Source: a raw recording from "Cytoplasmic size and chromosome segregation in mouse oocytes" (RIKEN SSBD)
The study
The authors artificially decrease or increase the cytoplasm of mouse oocytes (halving or doubling it), film controls alongside, and test whether cytoplasmic size affects the spindle, which forms without centrosomes, and chromosome segregation in meiosis I.

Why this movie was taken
It is one live confocal recording of many, collected to compare oocytes of different cytoplasmic size. Whether this oocyte is halved, doubled or control was not recorded, nor was its stage at the first frame. Left panel: fluorescence, maximum projection of 11 planes 4 µm apart, so depth is lost. Green (EGFP channel) is probably spindle microtubules and magenta (mCherry channel) probably chromosomes; both are inferred. Right panel: transmitted light, middle plane only. 0.119 µm per pixel, field 53 µm; 199 frames about 5.04 min apart, 0 to 998.3 min. Jumps of the whole field are probably the microscope re-centring. Images are smoothed, with fixed contrast per channel and uncorrected bleaching; a weak channel may show mostly background. 26 frames are missing and black. It was not chosen for its content and may be uneventful.

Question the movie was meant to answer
How do the two fluorescent signals and the oocyte change over time, and does this differ with cytoplasmic size?

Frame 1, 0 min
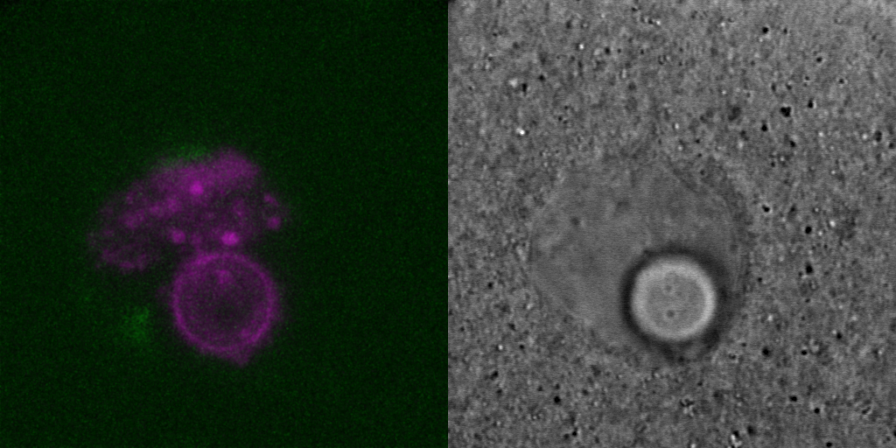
This mouse oocyte is still at the germinal-vesicle stage of prophase I; whether it has already been released from arrest is not shown. Its intact nucleus, the germinal vesicle, is a smooth, organelle-free area about 25 µm across within granular cytoplasm, and it holds one large, refractile nucleolus. The chromatin marker (probable) rims this nucleolus and spreads through a neighbouring cloud with brighter foci, likely clustered pericentromeric heterochromatin. A complete rim is typical of fully grown, transcriptionally quiet oocytes that are competent to mature (PMC10380668), although the projection flattens the arrangement.

The microtubule marker (probable) shows no spindle, only faint patches near the nuclear edge. These may be microtubules around acentriolar microtubule-organizing centres (MTOCs), which replace centrosomes here.

In other work, release from arrest activates CDK1, the envelope breaks down and the chromosomes condense. MTOCs and chromatin-driven nucleation then build a microtubule ball that becomes bipolar. Over hours, kinetochores attach and bivalents align, before anaphase I sends one set into a small polar body.

The experiment asks whether cytoplasmic volume changes this process, perhaps by diluting nuclear factors or supplying more spindle and MTOC material. The field lies within the cell, so its size class cannot be judged. The nuclear border is faint and slightly angular in places, but one frame cannot show whether breakdown is near.

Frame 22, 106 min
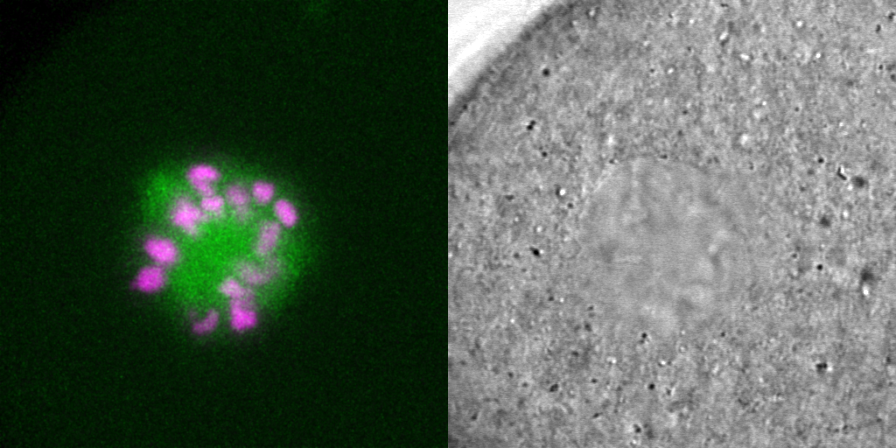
The oocyte breaks down its nucleus between 50 and 55 min and enters prometaphase I. At 50 min the nucleus and nucleolus were still intact, but the chromatin was already more threadlike, so condensation probably began before breakdown. By 55 min the nuclear border and refractile nucleolus are gone; the chromatin that rimmed the nucleolus has collapsed into one compact bright clump, tethered by strands to a net of condensing threads. By 66–71 min threads and clump have drawn together into a horseshoe of thick strands. Rising CDK1 activity probably drives this, dissolving lamina and nucleolus while condensin compacts the chromosomes.

Microtubules follow within about 10–15 min: their marker rises to roughly twice the cytoplasmic level inside the horseshoe by 71 min, then climbs steadily until at 106 min it fills a ball about 20 µm across, probably nucleated by MTOCs and by chromatin through RanGTP. The chromosomes are now separate, short bodies, presumably bivalents, mostly around the ball's periphery. In other mouse oocytes, such outward movement precedes a chromosome belt around the forming spindle. The ball excludes cytoplasmic granules and shows no clear poles.

The short stretches of cell edge in view, such as the arc at 40 min, suggest a diameter of roughly 80–95 µm, but they are too short to assign a size class.

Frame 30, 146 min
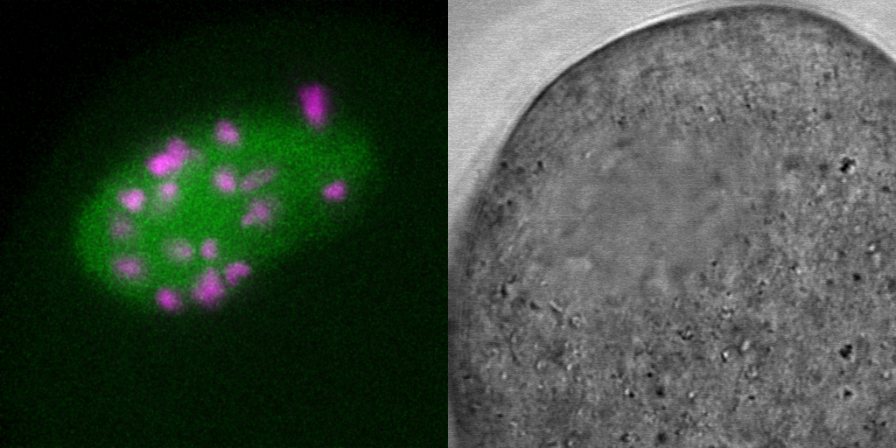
The microtubule ball is elongating into an axis: most of the growth comes by 126 min, and at 146 min the array is a barrel-like ellipse about 35 µm long but still roughly 18 µm wide. Stretching without widening fits kinesin-5 sliding antiparallel microtubules apart while MTOCs sort to the two ends, though neither is labelled and both ends remain broad and unfocused.

The bivalents lag behind. They spread along the spindle's length and surface instead of forming the belt I mentioned earlier, probably because kinetochore attachments are still weak and changing. One chromosome sits just outside the array near one end and stays there from 121 to 146 min; another lies near that same end. Such pole-side chromosomes would need to congress before anaphase.

The spindle now lies closer to the cell surface, but cell rotation could explain this as well as migration. The visible arc hints at a cell roughly 75 µm across, too uncertain to assign a size class.

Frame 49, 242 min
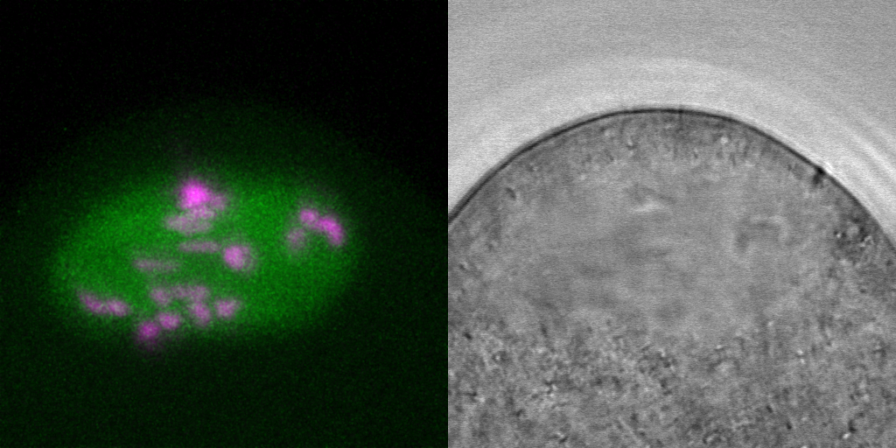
The spindle is now holding its size while its bivalents gather unevenly toward the equator. It remains about 35 µm long and 18 µm wide, with broad ends, so elongation has largely stopped and the work has shifted to attachment. Bivalents were still scattered at 192 min; by 227 to 242 min most lie in a loose middle band, several drawn out along the spindle axis. That stretching suggests homologous kinetochores pulled toward opposite poles. Brief stretching at 161 min fits attachments that form, fail and are corrected.

Congression is incomplete: small groups remain near both ends. The chromosome outside the array stayed there through 192 min; a group at that end now lies within the spindle margin and probably includes it. Anaphase has not begun.

The spindle lies roughly parallel to the nearby surface, though cell rotation obscures any migration. The cortex has become more curved beside it: the visible arc fits a circle of only 60–63 µm, against 70–80 µm before the spindle reached the surface. The cytoplasm cannot have shrunk that fast, so this is probably the spindle's end of the cell bulging, or an off-equator plane, and does not show a small oocyte.

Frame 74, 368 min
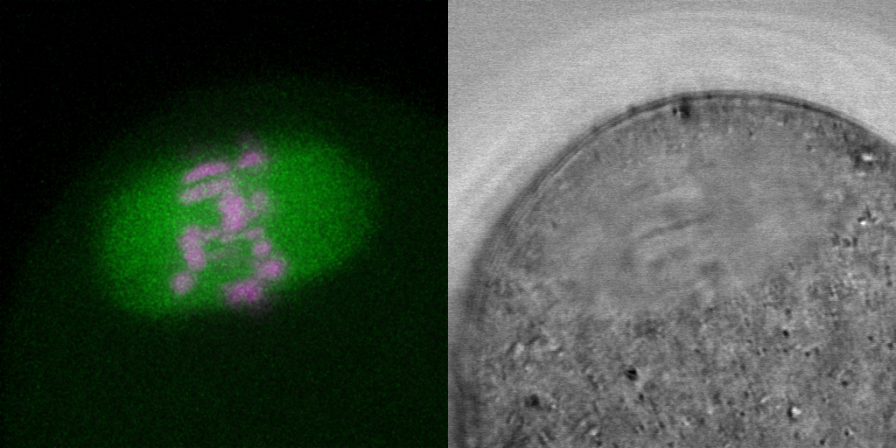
The oocyte has brought its remaining pole-side bivalents to the spindle equator, nearing metaphase I. The group at one end at 242 min is down to two bodies by 262 min, and by 303 min it has joined a broad band. One outlying bivalent at 328 min has rejoined by 368 min. Such congression usually combines CENP-E-driven transport with end-on capture, though neither is visible here.

The plate is still loose, about 12 µm deep, and several bivalents are stretched along the spindle axis, which suggests homologues under opposing tension. Some lie in two offset columns, but others still span the middle, so I would not call this anaphase. The checkpoint and APC/C inhibition probably still hold.

The spindle shortens gradually from about 36 to 32 µm while its width stays near 19–20 µm and its poles stay broad. Pulling by newly attached kinetochores could draw the array in as the bivalents align, although a slight tilt would look similar. Its changing orientation mostly accompanies movement of the whole cell, so migration remains unproven. The visible cell edge still fits a circle of 61–66 µm, but this is the arc beside the spindle, so it does not settle the size class.

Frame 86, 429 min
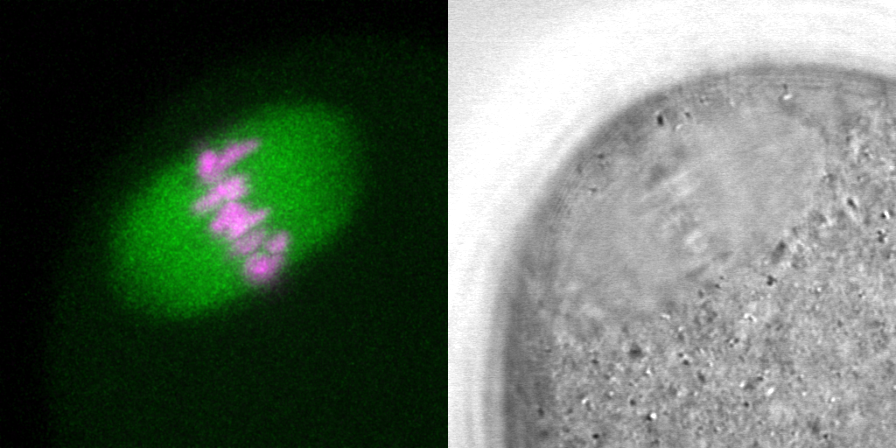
The oocyte is tightening its bivalents into a plate, reaching something close to metaphase I. Most of the narrowing is already made by about 388 min, when the stragglers of 368 min have closed in. The band then changes little through 418 min, with chromosomes on the spindle's inner side still straddling the equator, and takes a final step by 429 min to about 7 µm deep, with no bodies left near the poles. The last step may be exaggerated by a more edge-on view as the cell turns.

Several bivalents remain stretched along the spindle axis, the outermost strikingly so, and the two offset columns have not moved apart. This supports biorientation under tension rather than anaphase; chiasmata protected by cohesin are probably still holding homologues together.

The spindle stays about 30–32 µm long, with broad ends, and parallel to the surface, so neither pole is yet aimed at the cortex.

The longer visible arc now suggests a diameter near 73 µm. The smaller earlier estimates were probably local: the cortex beside the spindle was more curved, or the plane lay off the equator. A halved oocyte is therefore not supported, while a control-sized or larger cell remains possible.

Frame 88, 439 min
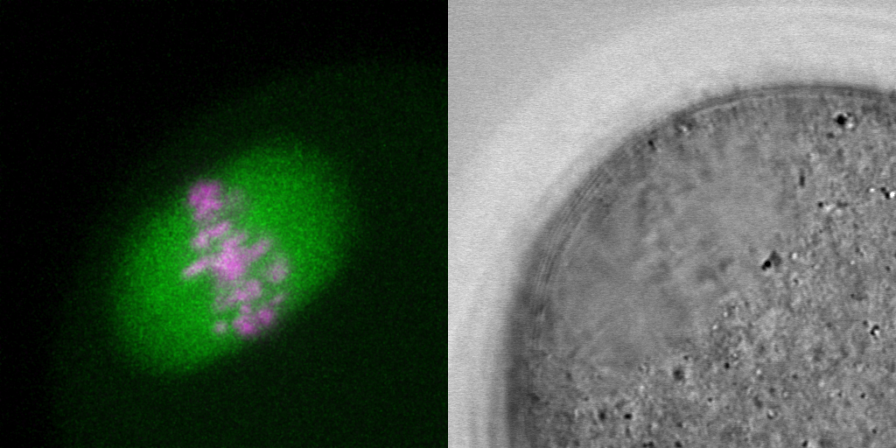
The oocyte has not clearly entered anaphase, but its bivalents no longer form the narrow plate of 429 min. The band is still just as compact at 434 min, apart from loose bodies on the inner side. By 439 min it is a ragged band roughly 10–11 µm deep, with several smaller bodies resolved on both sides of the equator.

Two readings remain open. The plate may be seen more obliquely: the cell and spindle keep shifting, the transmitted-light plane shows a different set of granules, and tilt alone would spread chromosomes apart in projection. Alternatively, some bivalents are oscillating on changing kinetochore attachments, or a few homologues are beginning to part. True anaphase I should next give two chromosome sets moving steadily apart; here a bright central mass still spans the equator.

The spindle stays about 30 µm long and broad-ended, with no anaphase elongation. Because the narrow plate persisted from 429 to 434 min, it was probably a real alignment rather than one flattering view, and its loosening within five minutes, without a matching change in the spindle's outline, leans toward a change in the chromosomes themselves.

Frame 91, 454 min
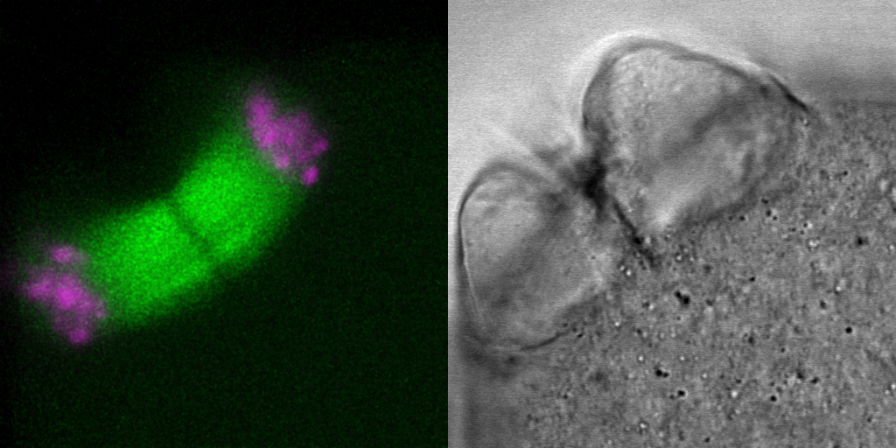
The oocyte has gone through anaphase I in under 15 minutes. By 444 min the homologues had parted into two sets about 21 µm apart; the gap grows to roughly 28 µm, then 33 µm, fast at first and then slowing. The loosening I saw at 439 min was therefore more probably anaphase beginning than just a tilted plate. APC/C has presumably triggered securin loss, and separase has cut arm cohesin.

The spindle first stretches past 40 µm, with microtubules still beyond the chromosomes; the sets then reach the array's ends, so spindle elongation and shortening chromosome-to-pole fibres both contribute. The remaining microtubules compact into a bright, narrow midzone. The thin gap across it is probably dense antiparallel overlap that excludes the marker. No chromosome is left between the sets, though copy number cannot be checked.

Because the spindle lies parallel to the surface, the cortex bulges over both halves, with a furrow cutting in between from the near side. Chromatin-derived RanGTP probably drives both bulges; which set will be expelled is undecided.

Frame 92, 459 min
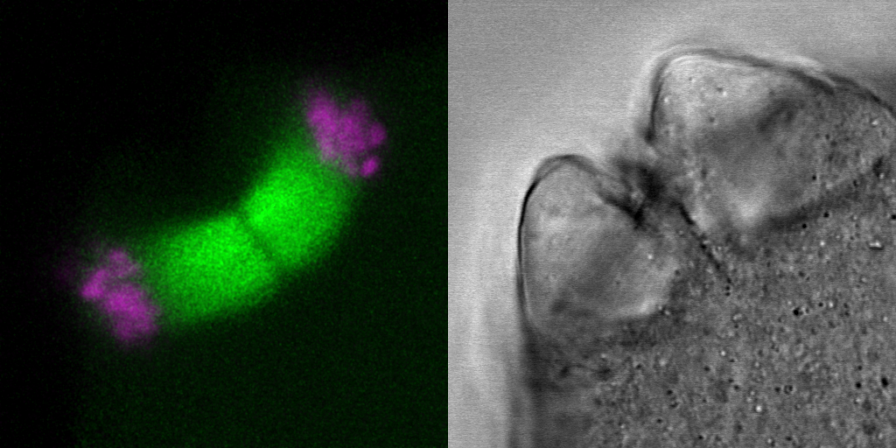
The oocyte has finished pulling its homologues well apart and is now in late anaphase or early telophase I, with the work shifting to division of the cytoplasm. The two chromosome sets are about 33 µm apart, only about 1 µm farther in five minutes, so anaphase movement has slowed sharply, with no laggard visible between them.

Microtubules remain dense on both sides of the midzone, fading toward the chromosomes. The gap across them matches a dark line in transmitted light, supporting a compact overlap plate, probably bundled by PRC1 and centralspindlin. The plate has narrowed slightly, from nearly 11 to between 9 and 10 µm across, so the array is being drawn in but is far from a midbody.

The furrow remains one-sided: the cleft between the bulges meets the plate's outer edge, while granular cytoplasm on the inner side shows no ingression. In other mouse oocytes, one-sided furrowing accompanies divisions that cleave off large polar bodies (PMC7341875). The spindle bends slightly more around the cleft, probably pushed by actomyosin, though cell rotation could contribute. Both bulges persist, so the set to be expelled remains undecided.

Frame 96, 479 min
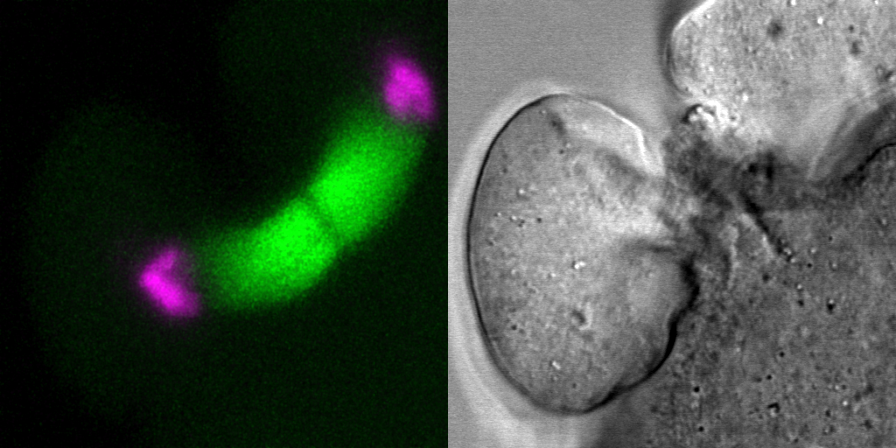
The oocyte is pushing cytoplasm into both cortical bulges while its chromosomes and midzone compact. The fully visible lobe grows steadily from about 17 to 27 µm wide and now holds granules. This fits contraction elsewhere in the cortex driving cytoplasm into softer regions, a stronger reason for the growth than the RanGTP signal I stressed, although a changed optical plane contributes.

From 469 to 479 min a sharp, wavy boundary develops between this lobe and the main cytoplasm, leaving a neck where the spindle enters. Membrane may therefore be closing in there, or the lobe may simply be folding over the cell.

Each chromosome set shrinks and brightens, its bodies merging into one mass, as expected for clustering without decondensation. The sets edge apart to about 36–37 µm. The midzone plate narrows from about 9.5 to 8 µm, suggesting constriction, but its inner end still meets granular cytoplasm. Cytokinesis is incomplete; with both lobes growing, the set to be expelled remains undecided.

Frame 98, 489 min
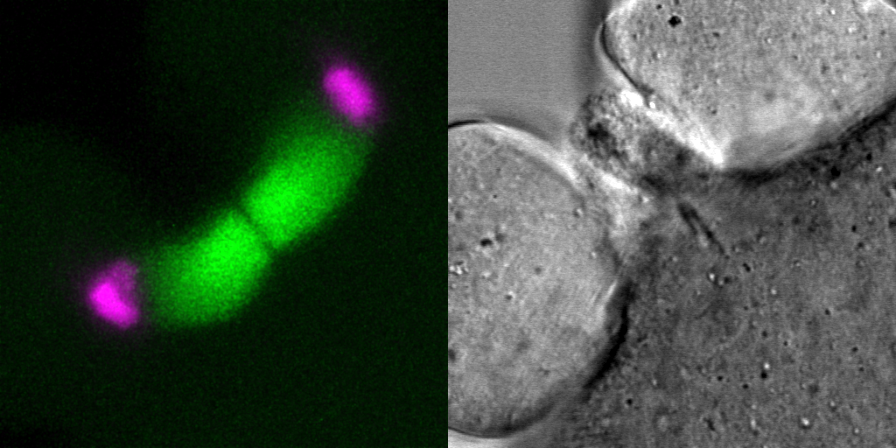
The oocyte is constricting its midzone while chromosome separation rests. The two sets remain about 37 µm apart, but the midzone plate continues to narrow over these ten minutes, from about 8 to 6.5 µm across. Cytokinesis is therefore progressing slowly, probably by actomyosin drawing in the array, although the plate's inner end still meets open granular cytoplasm and no membrane is seen there.

The cortical lobes are maturing as well. The fully seen one keeps its 38 µm length but loses its folds and rounds up, as expected if cytoplasmic inflow has slowed and tension has evened out. The other now has a similarly sharp border with the main cytoplasm. Each chromosome set appears to lie inside a lobe, with the midzone outside both, although projection prevents certainty. Probably both sets recruit cortical actomyosin through RanGTP.

A granular knob of cytoplasm is now clearer in the cleft, possibly squeezed between the lobes or simply better focused, so the cleft is not a clean furrow. Neither lobe is retracting, leaving the set to be expelled undecided.

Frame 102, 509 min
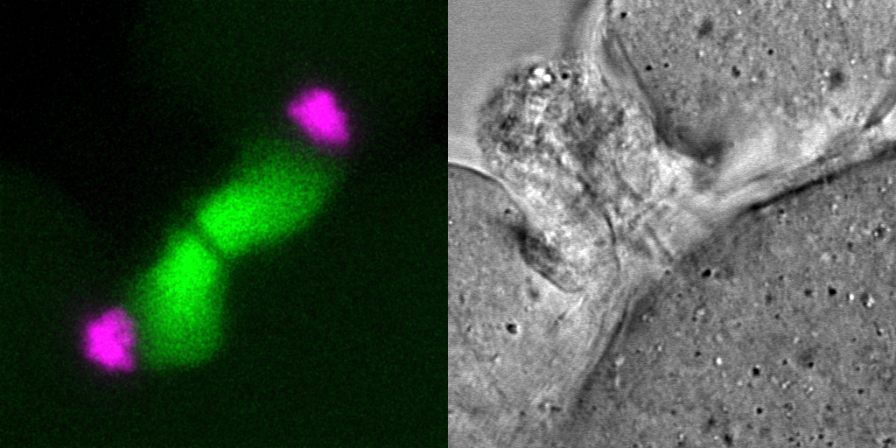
The oocyte is drawing its midzone out of the main cell body and toward the cleft. The plate lay about 5 µm to the main-body side of a line joining the chromosome sets at 489 min; it shifts steadily and now sits on that line, and the arrays' curve has reversed. A pale zone now separates the plate and both lobes from the granular main cytoplasm, so the plate's inner end no longer meets open cytoplasm. Membrane may be cutting in behind the midzone, perhaps through actomyosin contraction, though cell rotation could also reveal such a border. If real and complete, this would leave the main body without chromosomes, a strongly abnormal division.

The cleft knob grows continuously to about twice its width. It is vesicle-rich but shows almost none of the lobes' diffuse microtubule-marker signal, so my "squeezed cytoplasm" reading is doubtful; membrane or fragmenting material fits better.

The sets stay compact and 37 µm apart, and the plate is still 6–7 µm across, so abscission remains distant.

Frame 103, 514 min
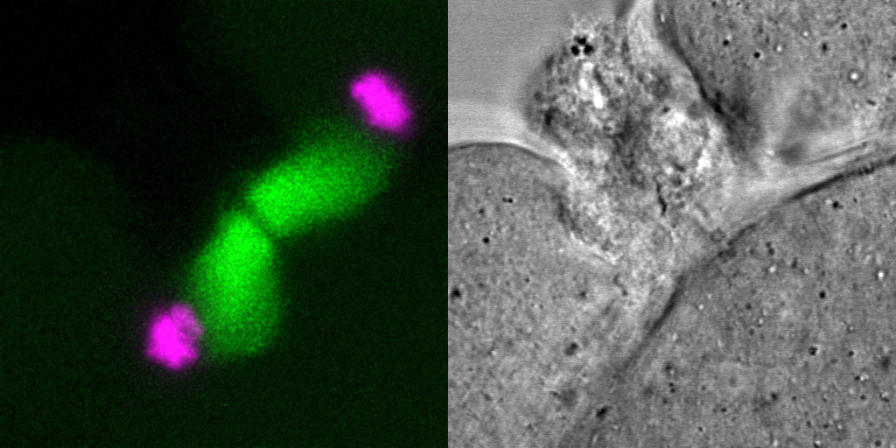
The oocyte's midzone keeps buckling toward the cleft, while chromosome separation stays finished: the sets remain about 37 µm apart. The midzone plate, on the line joining them at 509 min, now sits about 1.5–2 µm to its cleft side, and the two arrays meet at a sharper kink. The plate has not narrowed measurably, so whatever force acts here is displacing the midzone more than constricting it.

The pale border of the main cell body persists as a nearly continuous edge even though the focal plane has shifted, which favours membrane over a chance view. Cortical contraction behind the midzone could therefore be pushing it outward. In projection, however, the arrays still partly overlie this border, so a remaining cytoplasmic bridge cannot be excluded.

The cleft knob is broader and shows coarse, refractile vesicles, still without appreciable microtubule-marker signal. This fits fragmenting material, although refocusing contributes to the texture.

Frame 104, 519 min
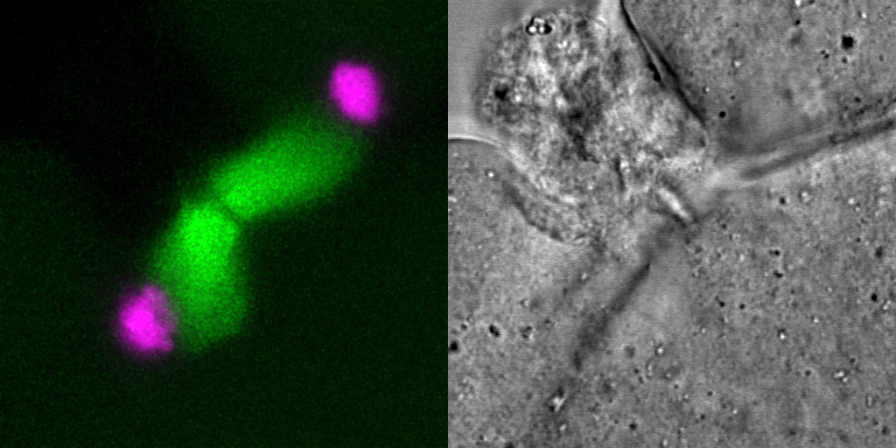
The oocyte's midzone keeps moving toward the cleft, more slowly than in the preceding interval, while chromosome separation stays finished at about 37 µm. The kink bulges about 2–2.5 µm past the line joining the sets, roughly 1 µm farther than at 514 min, and the angle between the two arrays closes slightly more. A step this small could include some shift of the cell, but it continues the earlier direction. The midzone plate is still about 6 µm across, so no further constriction is measurable.

The transmitted-light plane now resolves a refractile bar exactly where the two arrays meet, matching the plate's length and angle. It spans from the cleft knob to the point where the borders of the main body and both lobes converge. This strengthens the view that the midzone is a bridge between the lobes, with membrane, probably actomyosin-driven, advancing on its inner side. The array of the better-seen lobe still overlaps the main body in projection, so complete separation is unproven.

The knob looks broader and rounder, partly through refocusing, and remains coarse and nearly free of microtubule marker, fitting fragmenting material.

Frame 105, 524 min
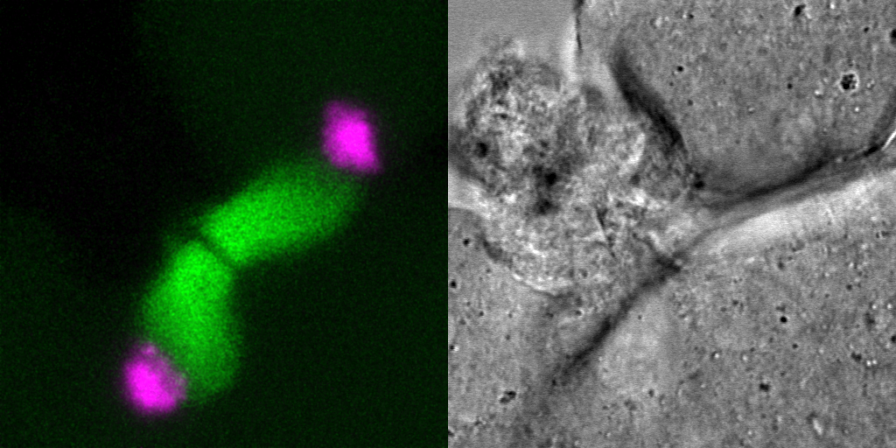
The oocyte's midzone is still buckling toward the cleft, with no sign of faster constriction. Its plate now sits about 3.5 µm past the line joining the chromosome sets, although cell rotation could contribute, while the sets stay 37 µm apart and the plate remains about 6 µm across. The arrays therefore bend as a hinge at their shared overlap, probably pushed by cortical actomyosin on the inner side.

The borders between the main body and both lobes are sharper, converging at the plate's inner end, and a clear gap opens beside one lobe. This supports membrane separating the compartments there. Beside the other lobe, however, the array overlaps a granule-poor patch on the main-body side of the border, and its chromosome set projects near or across that edge. Microtubules may thus still occupy main-body cytoplasm, so a chromosome-free main body, which I raised at 509 min, is less secure.

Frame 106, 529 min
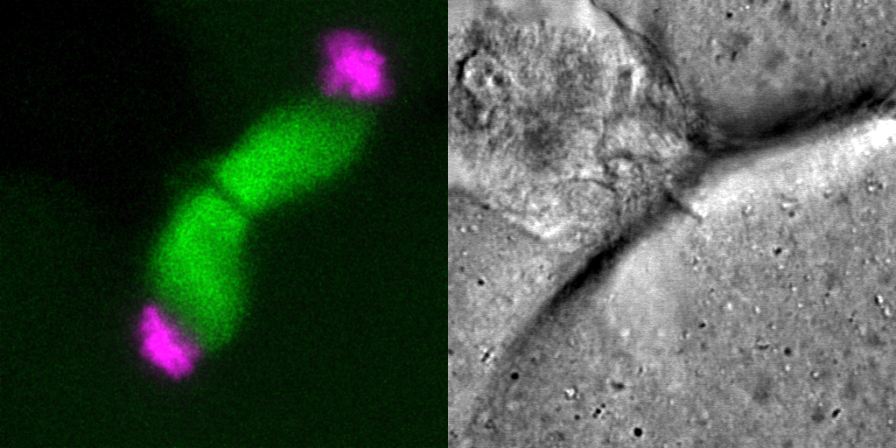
The oocyte appears to be keeping one chromosome set in its main body, so I now think the chromosome-free main body I raised at 509 min was probably wrong. The main body's edge is a sharper, continuous line, and one spindle half lies inside it over a granule-poor patch of similar shape, as expected where microtubules exclude organelles. The chromosome set at that end projects roughly 10 µm inside the same edge, while the other set still projects into a lobe. Most of the refractile midzone bar also sits on the main-body side, so the lobe-to-lobe bridge is doubtful too. A shifted focal plane probably revealed this, rather than membrane moving in five minutes, and projection still prevents certainty.

The sets measure about 39–40 µm apart, up from 37 µm, but turning into the image plane could explain that. The bend has not increased, weakening steady buckling, and the plate remains 5–6 µm across. Cytokinesis is still incomplete.

